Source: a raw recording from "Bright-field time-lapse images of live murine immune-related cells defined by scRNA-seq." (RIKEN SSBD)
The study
Single live mouse cells were filmed, then isolated by an automated cell picker and profiled by single-cell RNA sequencing, which gave each cell its type. One set covers three cell lines (T cell, leukemia, hematopoietic progenitor), the other primary blood CD4+ T, CD8+ T and B cells. The collection pairs label-free movies with sequencing-defined identities.

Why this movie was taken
It is one recording of many, not chosen for any event. It shows one cell assigned to the T cell line, apparently imaged in a mixture of the three lines (inferred from the file name). No treatment, stimulus or control is recorded; medium, temperature and substrate are unknown. Greyscale bright field, Nikon Ti2-E, 20x objective, one focal plane; there is no marker, and brightness is optical contrast that depends on focus. 30 frames, 1 min apart, 0 to 29 min. The field is 32 x 32 µm, enlarged 4x from 100 x 100 pixels (0.08 µm per pixel as shown), so fine detail is interpolated. Contrast is fixed; no frames were dropped or averaged. The crop appears re-centred on the cell in each frame (inferred), so travel across the dish cannot be read.

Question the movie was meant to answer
What do the outline, surface and internal texture of a live T-line cell look like over half an hour, and do they change?

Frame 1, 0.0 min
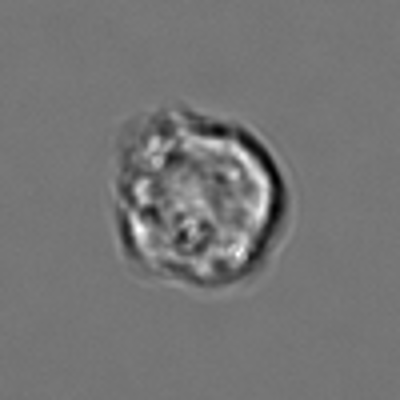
This is a single mouse T-line cell, a lymphoid cell grown in culture, about 14 µm across. A cell of this kind is mostly nucleus, wrapped in a thin cytoplasm holding mitochondria, vesicles and lipid droplets. Its outline is set by the actomyosin cortex under the plasma membrane: where cortical tension dominates the cell rounds up, and where actin polymerises or the membrane detaches from the cortex, ruffles or blebs form. In other T cells this cortex remodels within seconds to minutes, so one-minute sampling should catch slower shape changes but miss the fastest. The recording asks how stable surface and interior are over half an hour; with no stimulus recorded, any change is probably the cell's own behaviour.

At the start the cell is rounded but not symmetrical. More than half of its margin is a smooth, continuous arc, as expected of a taut cortex, while one flank is ragged, with faint, thin projections and small refractile bodies crowded beside it. That flank could be a ruffling or blebbing front, a trailing tail, or attached debris; only motion will tell. Inside, a broad, paler central area is probably nucleus, with granules around it and one compact cluster, perhaps vesicles or nuclear structure. The intact boundary suggests a live cell, but does not prove it.

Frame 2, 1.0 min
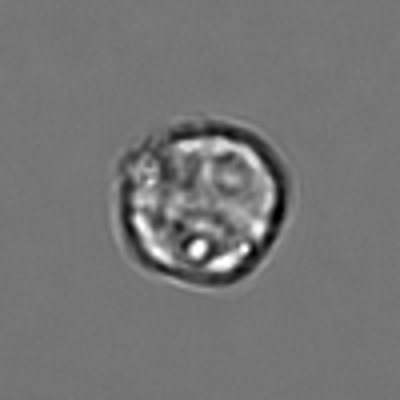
The cell is drawing in its ragged flank and rounding up. The loose projections have given way to a compact, still rough tuft on the same side, and the smooth margin now runs round most of the cell. The main body keeps its diameter of about 14 µm, so the change is local. Probably actin in the projections disassembles while myosin pulls the membrane back, a step that takes seconds to minutes in other T cells. This favours live, retractile membrane over passive debris, though a sticky fragment pulled against the surface could look similar, and front or tail remains undecided.

Inside, the compact cluster has become one bright, round body about 1.5 µm across, as a lipid droplet or vesicle would appear, and a fainter ring-like structure shows on the opposite side, perhaps a nucleolus or vacuole. The whole rim also has stronger contrast, so the cell has probably shifted in focus; these bodies need not be newly formed.

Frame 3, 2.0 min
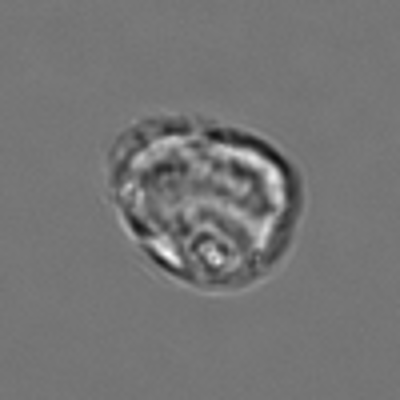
The T cell has stopped rounding up and is pushing out again, so the retraction at 1 min was one phase of a cycle rather than a settled state. At the formerly ragged flank, a broad, grainy fold now stands about 2 µm outside the bright inner contour, and the body is stretched to roughly 15 to 16 µm along its long axis. This looks most like a ruffle or lamella driven by branched actin, and it makes passive debris a less likely explanation for that flank. On the far side a smooth, featureless crescent has widened, perhaps a bleb where membrane has lifted off the cortex, though a tilt of the cell could also expose such a margin.

Inside, the bright round body now resolves into two or three closely packed specks within a ringed area, so my single-droplet reading was too simple: a vesicle or droplet cluster fits better. The nucleolus-like ring has blurred. Rim contrast has also dropped, so focus or rotation may explain these internal changes.

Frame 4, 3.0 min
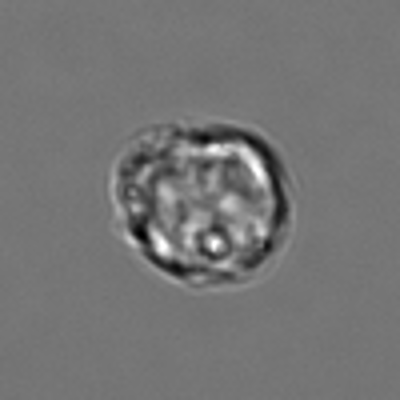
The T cell has drawn itself in again, from about 15 to 16 µm along its long axis to about 14 µm, and is nearly round. The grainy fold persists on the same flank but lies closer to the body, while the smooth crescent on the far side has narrowed to a thin margin. In other cells, blebs retract within a minute or two as actin and myosin reassemble beneath the membrane, so bleb retraction probably fits, though a cell tilting back would look similar. The fold's fixed position suggests a lasting polarity, but front or tail is still open.

Inside, the packed specks again appear as one bright, dark-ringed body, as at 1 min, and rim contrast has risen with it. Focus therefore probably explains both switches, and my vesicle-cluster reading at 2 min was too firm: a single droplet or vacuole is again possible. Part of the apparent size change may also be focus. Two small round bodies remain in the ruffled flank, probably vesicles.

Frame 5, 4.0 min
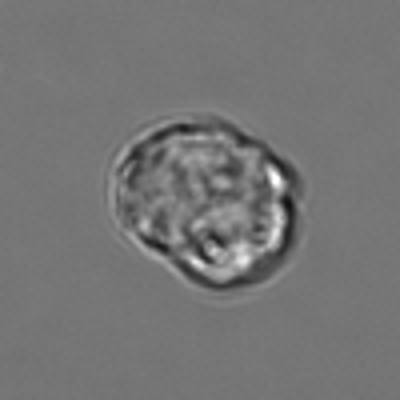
The T cell has merged its ruffled flank with the main body. The inner contour that set the grainy fold apart at 3 min is gone, and granular cytoplasm now reaches a smooth, continuous margin there. The long axis lengthens from about 14 to 15 or 16 µm while the short axis stays near 13 µm, and the projected area rises by roughly a tenth, back close to its 2-min value. Growth cannot be that quick, so the cell has probably flattened slightly or spread folded membrane and cytoplasm into view. Cytoplasm may have flowed into the fold as the cortex beneath it opened or remodelled; a tilt that hides the fold above or below the focal plane is the main alternative.

The opposite side has become lobed, with a shallow notch between two bulges and a smooth, granule-poor crescent beside the lower one. Uneven cortical tension would do this, and the crescent could be a new bleb.

The bright body stays in place but again looks like two closely apposed parts. Rim contrast remains strong on that side, so overall focus alone explains this less well than I said; a close pair of vesicles or droplets that turns is also possible.

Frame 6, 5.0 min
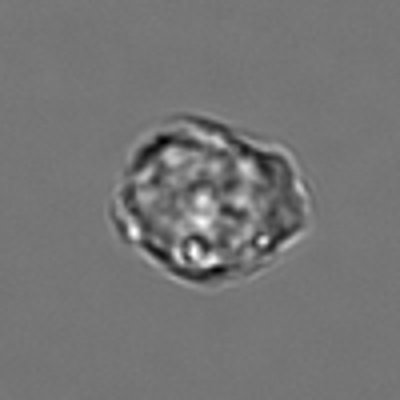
The T cell has reshaped the side opposite its original ragged flank: the two bulges and the notch between them have given way to one broad, blunt protrusion. It is about 3 µm deep and poor in granules, with faint texture, and the neighbouring smooth crescent has gone. The outermost margin advanced less than 1 µm, so this is mostly redistribution of membrane and cytoplasm. The angular outline fits an actin-supported lobe better than a round, clear bleb, though a filled or collapsing bleb is possible.

On the original flank a thin fold again stands outside the inner contour, and another has appeared along an adjacent side. The merging I described at 4 min was therefore transient, or partly a tilt. With both ends active, front and tail remain unassigned.

The large refractile body again has a dark ring and lies about 1.5 µm from its former place; a second, smaller ringed body, probably a vesicle or droplet, sits near the base of the new lobe. Rotation or focus could explain both changes.

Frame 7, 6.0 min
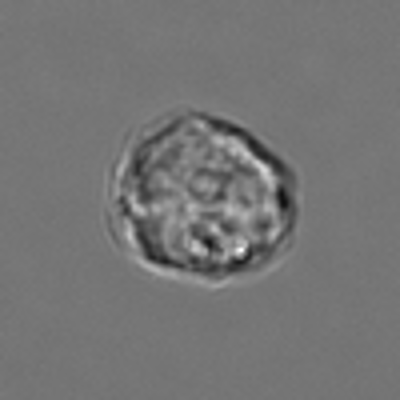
The T cell has taken back the blunt lobe it pushed out by 5 min. That side is now a smooth, tight arc with a thin clear margin, and the long axis has fallen from about 16 to 15 µm while the short axis stays near 14 µm, so the cell is almost round again. A lobe lost within a minute suggests actin disassembly or cortical contraction by myosin, with its cytoplasm returning to the body. It leaves bleb and actin-driven lobe equally possible. The fold along the adjacent side has also flattened, but a thin, faint margin persists along the original flank, the site most often active so far.

The small refractile body from the lobe's base now lies about 3 µm from the large one instead of 5 to 5.5 µm, if both are the same bodies; retraction would carry it inward, though rotation could too. The large body has lost its ring and looks like a dark centre between bright patches, probably from defocus or turning. A faint ring about 3 µm across in the central area could be a nucleolus, but may be overlapping texture.

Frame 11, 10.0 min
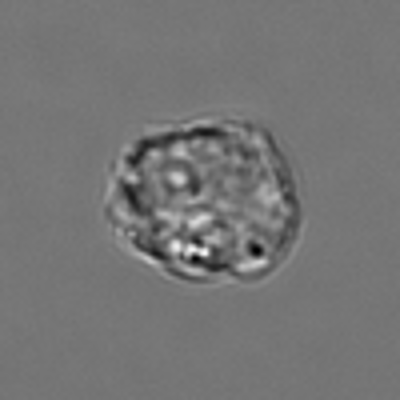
The T cell has left its near-round state and pushed out again, mainly on the side opposite its original ragged flank. A folded, lobed protrusion appears there by 8 min, bulges behind a notch at 9 min, and by 10 min remains as a smoother lobe about 5 µm wide. It has outlasted the lobe withdrawn by 6 min, which makes a simple bleb less likely; actin support, or cytoplasm held behind a constricted cortex, is probable. Overall size stays at about 15 by 13 to 14 µm, so the cell is redistributing its contents rather than swelling.

A small bulge, about 2 µm across, beside the original flank at 9 min is gone a minute later, quick enough for a bleb. My suggestion of lasting polarity at that flank now looks weak, because both sides protrude.

The refractile cluster stays near the same margin, probably vesicles or droplets. A compact dark body now lies in the lobe, perhaps an organelle carried in, and a ringed body of about 2.5 µm could be a nucleolus or vacuole, though focus alters both.

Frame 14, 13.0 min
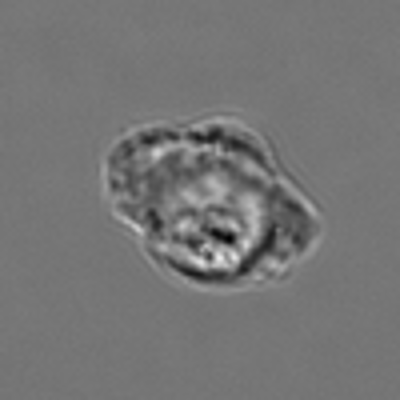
The T cell has switched from one lobe to two, pushing out at opposite ends and stretching from about 15 to 18 µm, its longest shape so far. The 10-min lobe flattens first, while the end near the original flank sharpens at 11 min. By 12 min that end is a lobe behind a notch, and by 13 min it is broader and granular. Cytoplasm has probably flowed in through a local opening in the cortex.

At the other end, a thin fold already stands outside the body's margin at 12 min, and by 13 min an angular, straight-edged protrusion about 4 µm deep projects there. It probably grew from that fold. Its corner and faint texture fit an actin-supported lamella better than a round, clear bleb. Simultaneous protrusion at both ends argues against a settled front and tail, although turning may bring hidden membrane into view.

A curved inner contour separates this protrusion from the main body and could be the nuclear edge or the body's own margin. The dark body I took for an organelle reaches the very edge at 11 min and is not identifiable at 12 min, so a surface particle is equally possible.

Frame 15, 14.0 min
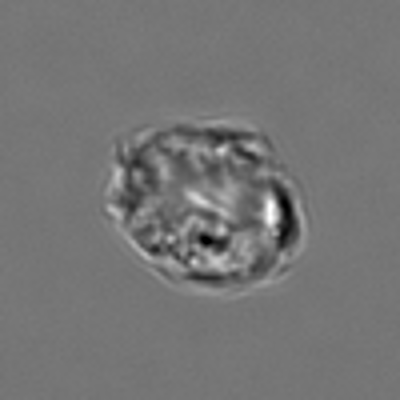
The T cell has taken back its angular protrusion within a minute and shortened from about 18 to 16 µm. That end is now a rounded cap, and the cell is compact again at about 16 by 14 µm. Probably the protrusion's actin came apart while the cortex contracted; such quick loss shows it was not a stable leading edge, but does not prove what built it. The granular interior largely keeps its arrangement, turning by only about 10° in the plane, so the loss is unlikely to be a turn of the whole cell in the plane; a tilt could still hide part of it.

The opposite lobe behaves differently: it keeps its place, but its smooth margin has broken into small, ragged folds, as ruffling or partial collapse would produce. The two ends therefore did not withdraw together.

A strong dark crescent with a bright inner patch now lies just inside the rounded cap. If it is the 13-min inner contour, the body's margin or a membrane fold fits better than the nuclear edge. A dark refractile body within the granule cluster, separate from the one that reached the edge at 11 min, stays within about 1 µm of its 13-min place. A bright streak, roughly 4 µm long, crosses the central area, perhaps a nuclear or surface fold, though a focus shift could reveal it.

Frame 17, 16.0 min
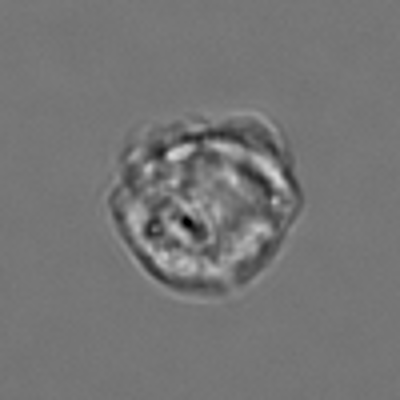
The T cell has moved its surface activity from its two ends to the side between them. The ragged lobe near the original flank smooths within a minute, while a notch forms on this side. By 16 min a clear, smooth dome, about 5 µm wide and 2 µm high, rises near the notch, with lower, uneven bumps beside it. The long axis stays near 16 µm, but the cell widens from about 14 to 15 µm. The dome's round, granule-poor form fits a bleb, with cytosol pushing membrane off the cortex, better than earlier angular lobes did. A ruffle seen edge-on, or a tilt, remains possible.

A long inner contour beneath the dome and bumps probably marks the cell body's edge. It ends near two sharp corners, perhaps tension points or folds.

The 14-min crescent disappears within a minute, so a transient fold or focus effect is likelier than a lasting nuclear edge. The dark refractile body drifts inward about 2 µm, and a ringed body of about 1.5 µm, probably a vesicle or droplet, comes into view beside it.

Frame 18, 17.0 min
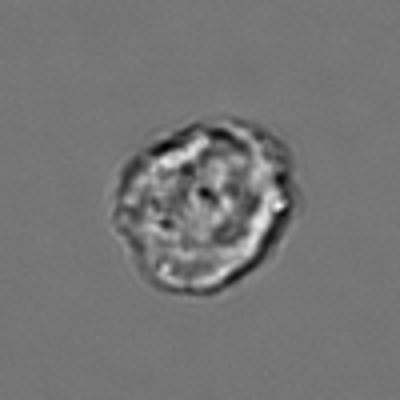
The T cell has pulled in most of the surface activity on its side and compacted from about 16 by 15 to roughly 15 by 14 µm. The low bumps have given way to a nearly straight, strongly outlined margin, and both sharp corners are blunted, leaving only a small ragged point at one. Probably the cortex contracted and drew loose membrane back; straighter, taut edges fit that.

The clear dome has not simply vanished. A flatter, grainy fold up to about 2 µm wide remains at its flank, outside a distinct inner contour. A bleb that is regaining its actin cortex and retracting would look like this, but a ruffle turning toward us would too, so my bleb reading stays tentative.

At the opposite side a smooth, granule-poor zone lies inside the unadvanced margin, probably displaced cytoplasm rather than new protrusion. The dark body, if the same one, lies about 2.5 µm further inward, and its ringed neighbour has become a dark speck; the stronger rim contrast suggests focus or turning contributes.

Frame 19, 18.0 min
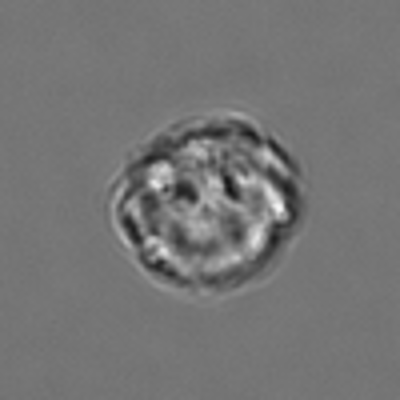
The T cell has kept its compact form, about 15 by 14 µm, but has folded its surface again instead of finishing its retraction. The grainy fold beside the former dome has become a straight-edged flap about 4 µm long, set off from the neighbouring margin by a sharp notch. A retracting bleb should shrink and smooth, so an actin-supported ruffle seen edge-on now fits this fold better than my 17-min bleb reading.

The straight, taut-looking margin has also turned uneven, so any cortical contraction there was brief. The small ragged point has given way to a smooth double contour. The granule-poor zone on the opposite side is no longer distinct, which weakens my displaced-cytoplasm explanation.

Inside, two dark bodies now lie about 3.5 µm apart, one of them toward the flap, perhaps vesicles or droplets; I cannot match either securely to the earlier one. A faint outer contour now surrounds much of the rim, so a focus shift probably contributes to these internal changes.

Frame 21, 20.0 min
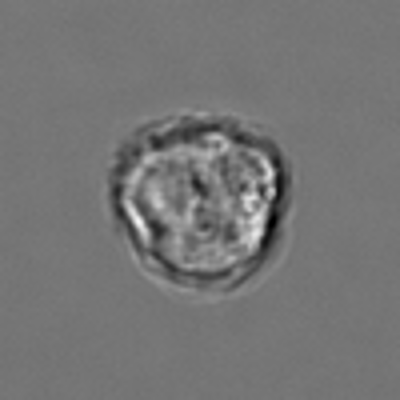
The T cell has withdrawn the straight-edged flap within a minute and rounded up, from about 15 by 14 to roughly 14 by 14 µm. By 19 min a smooth, strongly outlined margin replaces both flap and notch, and it is still there at 20 min. Probably the flap's actin disassembled while the cortex drew the membrane in. So the fold outlived its dome by only a minute or two, and retraction speed cannot separate ruffle from bleb.

Activity has not stopped: on the side across from the lost flap, a ragged fold up to about 2 µm wide now stands outside a bright inner contour. This again suggests local, shifting protrusion, although tilt could expose such a band.

Two small refractile bodies, each about 1 µm or less, sit at the rim near the lost flap at 19 min, one just inside and one at its outer edge; a minute later several specks crowd just inside. They are perhaps vesicles, or surface particles drawn in. The interior keeps its orientation from 18 to 19 min, so turning in the plane does not explain the loss of the flap. By 20 min the paired dark bodies are gone: one dark streak and a faint ring, about 1.5 µm across, now occupy the central area, so tilt or focus probably contributes.

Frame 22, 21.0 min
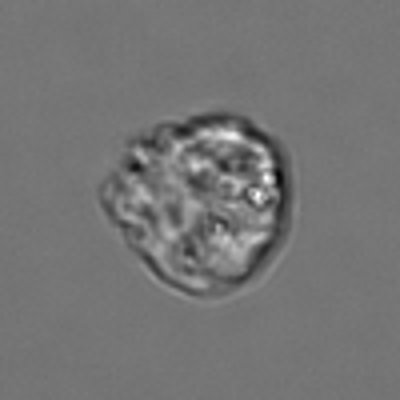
The T cell has turned the ragged fold of 20 min into a broad, lobed flank that is continuous with the body. The bright inner contour behind the fold has broken up, and granular texture now reaches a scalloped margin there. The outermost edge advances less than 1 µm and the cell measures about 15 by 14 to 15 µm, so cytoplasm probably flowed into the fold as the cortex beneath it opened, much as I proposed at 4 min. A tilt that brings the fold into the same plane as the body remains possible. The uneven bumps and notches fit ruffling better than one round bleb, while the opposite margin stays smooth and taut. This asymmetry recalls the first frame, but earlier switches make lasting polarity doubtful.

The specks near the smooth margin now appear as a ringed, bright body about 2 µm across, perhaps the same droplet or vesicle cluster in different focus. A dark spot of about 1 µm in the lobed flank could be a granule, or a deep fold.

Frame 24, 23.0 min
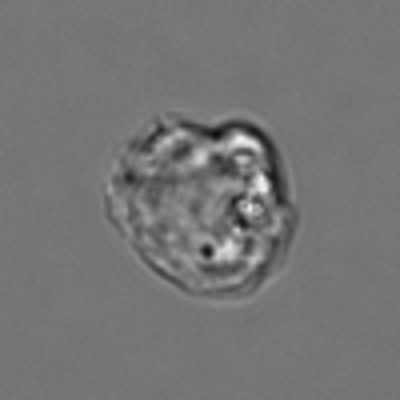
The T cell has pushed out and partly withdrawn a new angular lobe, this time where its smooth margin meets the lobed flank. At 22 min the lobe forms a sharp peak about 2.5 µm above a neighbouring notch and stretches the cell from about 15 to 16 µm. By 23 min it is a rounded shoulder only about 1 µm above the notch, and the cell is back to roughly 15 by 14 µm. The peak's long, straight edge fits actin-supported membrane under tension better than a round bleb, and its rounding fits loss of that support or cortical contraction. Turning could contribute.

The lobed flank has become lower and more even, while a thin, clear fold now stands out beside the smooth margin's other end. Activity thus spread into the side I called taut at 21 min, again arguing against fixed polarity.

The refractile body stays near this margin, elongated at 22 min and speckled at 23 min, so a lasting vesicle or droplet cluster seen at changing focus or angle is likely.

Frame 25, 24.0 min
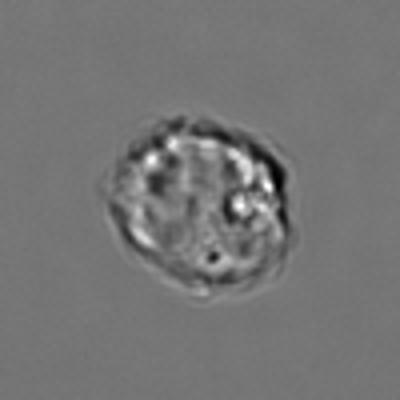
The T cell has finished withdrawing its angular lobe: the shoulder and its notch are gone, replaced by one gently sloping, strongly outlined margin with a blunt corner. Across that side the cell narrows from about 14 to 13 µm, while its long axis stays near 15 to 16 µm, so it is now oval rather than round. The lobe thus lasted about two minutes, probably losing its actin support while the cortex contracted; turning could account for part of the narrowing.

The thin fold beside this margin has flattened, leaving a faint outer contour, but the neighbouring lobed flank stays uneven, so retraction is again local.

The refractile cluster once more shows one bright body with a dark edge, about 1 µm from its former place, as expected of the same vesicles or droplets at another focus or angle. A dark granule about 1 µm across near the opposite margin moves less than 1 µm and keeps its form. That makes a large rotation within this minute less likely.

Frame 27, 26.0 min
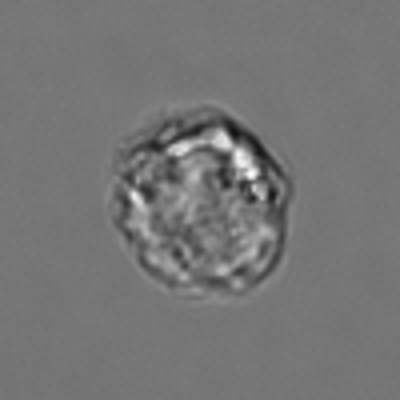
The T cell has rounded up from its oval form, at about 15 by 14 µm, while new surface folding breaks out across the flank facing away from the refractile cluster. By 25 min that flank's smooth edge has become faint, uneven folds. By 26 min its lower part is a tighter, scalloped outline, but next to it a thin fold still stands 1 to 2 µm outside the inner contour. Probably actin drove shallow ruffles as the cortex loosened, then contraction drew part of the membrane back; turning could expose similar folds. The recovered width means the 24-min narrowing was temporary and need not reflect volume loss.

Near the cluster, the rounded margin of 25 min becomes straighter and angular, with a small clear pocket at one corner, perhaps lifted membrane.

The cluster shifts about 2 µm toward the margin within the first minute and becomes speckled. The dark granule cannot be matched securely now, so the limited-rotation argument from 24 min does not extend to this interval. The finer central texture may reflect focus.

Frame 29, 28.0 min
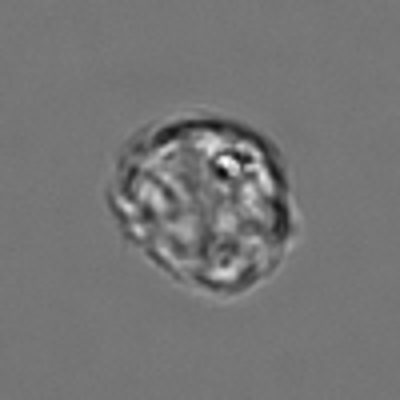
The T cell has smoothed and tightened the margin beside the refractile cluster, while its surface folding moves along the opposite flank. The angular corner and clear pocket there give way by 28 min to a rounded, strongly outlined arc, and the neighbouring thin fold is drawn in to a faint outer contour. Probably the cortex contracted and recovered loose membrane. On the opposite flank, the scalloped edge becomes a double-contoured band 1 to 2 µm wide at 27 min, then a straighter edge with a ragged, pointed end. A shallow ruffle forming and partly flattening fits. A tilt could do the same, but the interior keeps its orientation from 26 to 27 min, so turning in the plane is unlikely to have made the band. Overall size stays near 15 by 14 to 15 µm, so membrane is again being rearranged without visible growth.

A low, clear bulge near the arc's far end persists for at least a minute, perhaps a small bleb or thin fold.

The cluster again shows a bright, dark-edged body, as vesicles or droplets would on turning or refocusing. If it is the speckled cluster of 26 min, it has moved roughly 3 µm, mostly along the margin rather than inward. A ringed body of about 2 µm at 28 min could be a vacuole or nucleolus; the central streaks change direction between 27 and 28 min, so they are not lasting landmarks.

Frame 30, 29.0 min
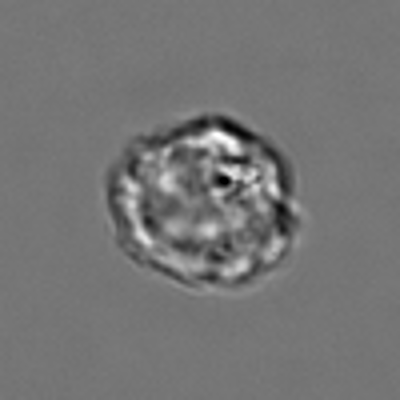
The T cell ends the recording still reshaping its surface. The arc that looked taut at 28 min has become angular, with two straight sides meeting at a blunt corner. Across the cell, the ragged, pointed end has filled out into a smoother band 1 to 2 µm wide, outside a bright inner contour. Probably cortical tension became uneven on one side while a shallow ruffle spread on the other, though turning could contribute. Size stays near 15 by 14 µm, and the small clear bulge persists, so rapid bleb retraction fits it less well.

The refractile cluster lies about 1 µm further inward and now shows a dark spot among bright specks, probably the same vesicles or droplets refocused. The ringed body of 28 min is not distinct.

Over half an hour, this cell's outline changed minute by minute without lasting polarity, division or visible collapse, which favours a live cell with an active cortex. Its internal texture also changed, but one focal plane cannot separate organelle movement from turning.

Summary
A lymphoid cell's outline reflects cortical tension working against actin-driven protrusion and local membrane detachment. This T-line cell remained roughly 13–16 µm across for most of the half hour, and its projected area stayed near 150 µm², varying by about 3% with no clear trend, so it repeatedly redistributed membrane and cytoplasm without visible growth. It began with a ragged flank (0 min), drew it in, and pushed a blunt lobe from the opposite side by 5 min, which was gone by 6 min. It protruded at both ends by 13 min, stretching to about 18 µm, then shortened within a minute. At 16 min it raised a smooth dome, bleb-like at first, beside lower folds. It was nearly round at 19–20 min apart from one fold, scalloped along one flank at 21 min, peaked at 22 min, and still angular and folded at 29 min. Probably actin assembly and pressure pushed membrane out while actomyosin drew it back. No molecules were labelled, and tilting or refocusing may account for some changes. Turning in the plane is unlikely to explain those between 13 and 16 min, when the interior largely kept its arrangement from minute to minute while the surface changed.

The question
The movie answers this partly. The outline clearly changes: it is mostly rounded, with lobes, folds and corners that often appear or disappear within a minute (compare 0, 5, 16, 21 and 29 min). The surface combines smooth, taut-looking arcs with ragged or scalloped stretches, and active sites shift without lasting polarity. The interior is granular, with refractile bodies that are probably vesicles or droplets; no nuclear boundary is secure. Its appearance holds over some intervals and changes within a minute in others, but one focal plane cannot separate organelle movement from tilting or defocus. I saw no division or collapse, which supports viability without proving it. One cell cannot define the T-line type. Two other T-line cells and one hematopoietic progenitor in the same collection also form shifting lobes and corners, so this restlessness is not peculiar to this cell and probably does not identify the type.

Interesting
1. Protrusions came and went at changing sites. This could reflect a spontaneously excitable cortex, or weak adhesion that prevents stable polarity. In primary CD8+ T cells, lowering Arp3 replaces lamellipodia with blebs (PMC7028084), so both kinds of protrusion are plausible here. I am fairly confident of the shape changes, less so of the cause. Filming F-actin and myosin every few seconds, with Arp2/3 or myosin inhibitors and on adhesive or non-adhesive surfaces, would test this.

2. The margin sometimes formed sharp corners (5, 16, 22 and 29 min). These might be actin-supported edges or adhesion points under tension; tilted folds could look alike. Confidence is low to moderate. Three-dimensional membrane and actin imaging, with interference reflection for contacts, would distinguish them.

3. Refractile bodies recurred near the margin but on different sides: beside the lobe's base at 5 min, inside the smooth arc at 21 min. The cell may turn, organelles may move, or these may be different bodies. Confidence is low. Lipid-droplet and lysosome dyes, with a nuclear label and fast z-stacks, would identify them and measure rotation.

